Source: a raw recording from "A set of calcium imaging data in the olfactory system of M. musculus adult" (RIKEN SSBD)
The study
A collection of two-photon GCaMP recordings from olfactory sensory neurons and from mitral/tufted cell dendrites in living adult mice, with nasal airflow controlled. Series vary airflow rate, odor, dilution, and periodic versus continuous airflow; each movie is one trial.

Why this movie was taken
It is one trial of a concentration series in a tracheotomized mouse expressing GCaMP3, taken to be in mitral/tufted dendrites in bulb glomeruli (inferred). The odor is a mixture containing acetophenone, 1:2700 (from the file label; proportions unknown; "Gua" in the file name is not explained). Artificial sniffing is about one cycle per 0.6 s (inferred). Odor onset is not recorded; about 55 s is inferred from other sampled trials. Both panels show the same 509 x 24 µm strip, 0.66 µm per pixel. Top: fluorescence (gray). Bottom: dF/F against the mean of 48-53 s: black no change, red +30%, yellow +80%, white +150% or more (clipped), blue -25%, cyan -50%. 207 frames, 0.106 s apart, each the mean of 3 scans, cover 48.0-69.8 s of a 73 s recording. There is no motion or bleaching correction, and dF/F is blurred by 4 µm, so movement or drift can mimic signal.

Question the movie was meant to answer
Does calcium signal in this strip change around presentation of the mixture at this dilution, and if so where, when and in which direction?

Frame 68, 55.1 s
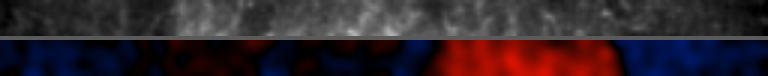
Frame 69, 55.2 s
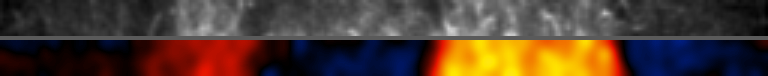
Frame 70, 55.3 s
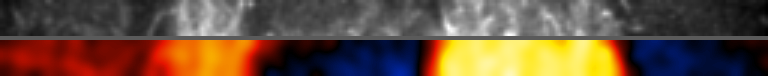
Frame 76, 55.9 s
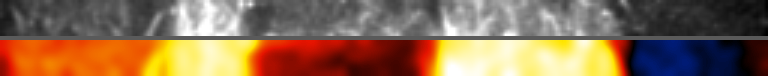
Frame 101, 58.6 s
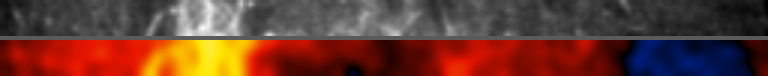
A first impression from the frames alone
Two strongest odor responders diverge: one fades with each sniff, the other holds a plateau. Seen: both glomeruli exceed 100% within about 1 s. The first glomerulus then steps down with each 0.6 s cycle to near baseline by 60.9 s, while the small tuft still cycles between about 70% and 100% and collapses only around 61.3-62.1 s. Waning odor alone would not readily produce such unequal decay. Inference: receptor-specific adaptation of sensory neurons, unequal presynaptic inhibition, or different components of the mixture driving the two glomeruli with different time courses. The background does not predict the divergence, and it recurs in the 1:300 trial cited in the notes.

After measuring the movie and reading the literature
One odor-driven glomerulus fades while its neighbor holds
In both trials examined from one mouse, one odor-responsive glomerulus lost nearly all of its response within a few artificial sniffs of a roughly six-second smell, while a nearby one kept more than 80% of its own.

The cause could not be tested: no sensory-axon or glutamate imaging, single components, odor record, drug, or repeat at one dilution was available. What is seen is a difference in time course, in 2 of 2 trials from one mouse, between one pair of glomeruli.

Each glomerulus collects axons of sensory neurons that share a receptor, so neighbours are parallel readouts of one odor pulse. Here one glomerulus (G1) rises first, peaks, and then loses its response over the following sniffs: late/early ratio 0.09 at 1:2700 and 0.01 at 1:300. The small bright tuft keeps 0.82 and 0.85, falling only as the odor response ends near 61 s. Every block of G1 fades, 13 of 13 in each trial, and the result survives changes of window and common-mode subtraction. Motion, clipping, averaging of three scans, or the excerpt could not produce opposite outcomes in the same frames. The first reader's tuft amplitudes were low, but the divergence is right.

The favoured reading, at about 55%, is adaptation of G1's sensory input. G1's early onset and large relative change fit it, as do a shorter fitted decay and loss of sniff modulation at 1:300. Several measurements weaken it. The tuft has the larger absolute change yet holds. G1's onset and peak hardly differ between dilutions, its first two cycles decline equally, and half-times differ by only 0.3 s. The left region, which also sags, shows no dependence on dilution. After odor at 1:2700, G1 sinks again to -0.30 for no known reason. Presynaptic or other bulb inhibition (about 25%) and unequal component timing (about 15%) remain open, so the first reader's list of causes can be neither confirmed nor refuted.

The result is already known in kind. PMC8059884 reports, under artificial inhalation, that higher concentration makes glutamate input adapt strongly in some glomeruli and not others and weakens coupling to inhalation; its Fig. 5E caption describes the most sensitive glomerulus adapting more while others facilitate. PMC8474650 reports heterogeneous output adaptation with a contribution from the bulb. PMC4585128 places habituation mainly in the periphery and cites Lecoq 2009 for fast adaptation; that paper could not be opened. The source paper was not found, and the record has no text.

One less ordinary detail is weak: after 1:300, G1 no longer follows clean airflow while the right region does. It is seen in 1 of 2 trials in that form, and the non-fading tuft also loses most of its rhythm in both, so it is not tied to fading.

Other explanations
1. Bulb circuit inhibition, presynaptic or postsynaptic, about 25%. For: the middle glomerulus joins at 55.8-56.3 s as G1 begins to fade; PMC8474650 finds more adaptation in output than input; G1's late unexplained sinking to -0.30 shows it can be pushed down without known odor. Against: PMC8059884 found little evidence for postsynaptic suppression, which leaves presynaptic inhibition open. Missing test: receptor block or axon imaging.
2. Components of the mixture with different time courses, about 15%. For: proportions unknown, no photoionization trace; the middle glomerulus rises about 0.5-1 s after the others. Against (inference): a depleting component should not end sooner at the stronger dilution, but that rests on one trial per dilution. Missing test: components alone.
3. Indicator ceiling hiding tuft adaptation, about 5%. For: tuft peak is almost the same at both dilutions (1.97, 2.16). Against: it keeps 0.26 modulation and the weak middle glomerulus does not fade in 1:2700.
4. Motion, bleaching, display, averaging or excerpting, under 1%. Three-scan averaging gives 0.1 s steps against a 4 s divergence; both rise and end of the response lie inside the excerpt; the same frames contain both outcomes.

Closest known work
Nearest: PMC8059884 (opened; text and captions only). Anesthetized mice, 2 Hz artificial inhalation, 4 s odor, 189 glomerulus-odor pairs. Same: adaptation in some glomeruli and not others under one odor, more at higher concentration (3x to 10x, p = 3.7e-10), falling inhalation coherence (0.86, 0.75, 0.56). Fig. 5E caption, awake: the most sensitive glomerulus adapts more while others facilitate. Differs: glutamate sensor and single odorants for the concentration data; here GCaMP3, a mixture, about 1.7 Hz. Nothing about the divergence is left as new in kind.
PMC8474650 (opened): mitral/tufted output adapts more than input over repeated pulses and varies among glomeruli.
PMC4585128 (opened): habituation after 30 s odor traced to the periphery, relatively uniform across glomeruli at moderate concentration; cites Lecoq 2009 for fast peripheral adaptation at high concentration in rats.
Lecoq 2009, PMC6666444: could not be opened; known here through a check.
PMC11908152 (opened): heterogeneous concentration responses including acetophenone; says its non-monotonic decrease is not rapid adaptation.
PMC5890244 (opened): diverse responses of cells of one glomerulus; uses only the first sniff to avoid adaptation.
PMC11753175: could not be opened.

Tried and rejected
Global waning of odor (tuft and middle hold to about 61 s). Motion, clipping, duplicate frames. Window choice and common-mode signal (result holds). Exponential fits for tuft and left region (unconstrained or unstable; not used). Color-panel decoding to absolute dF/F (scale anchors only). 'Most strongly driven glomerulus fades' was dropped: true for relative, false for absolute change. 'Stronger odor, faster fading' was narrowed to G1, one trial per dilution.

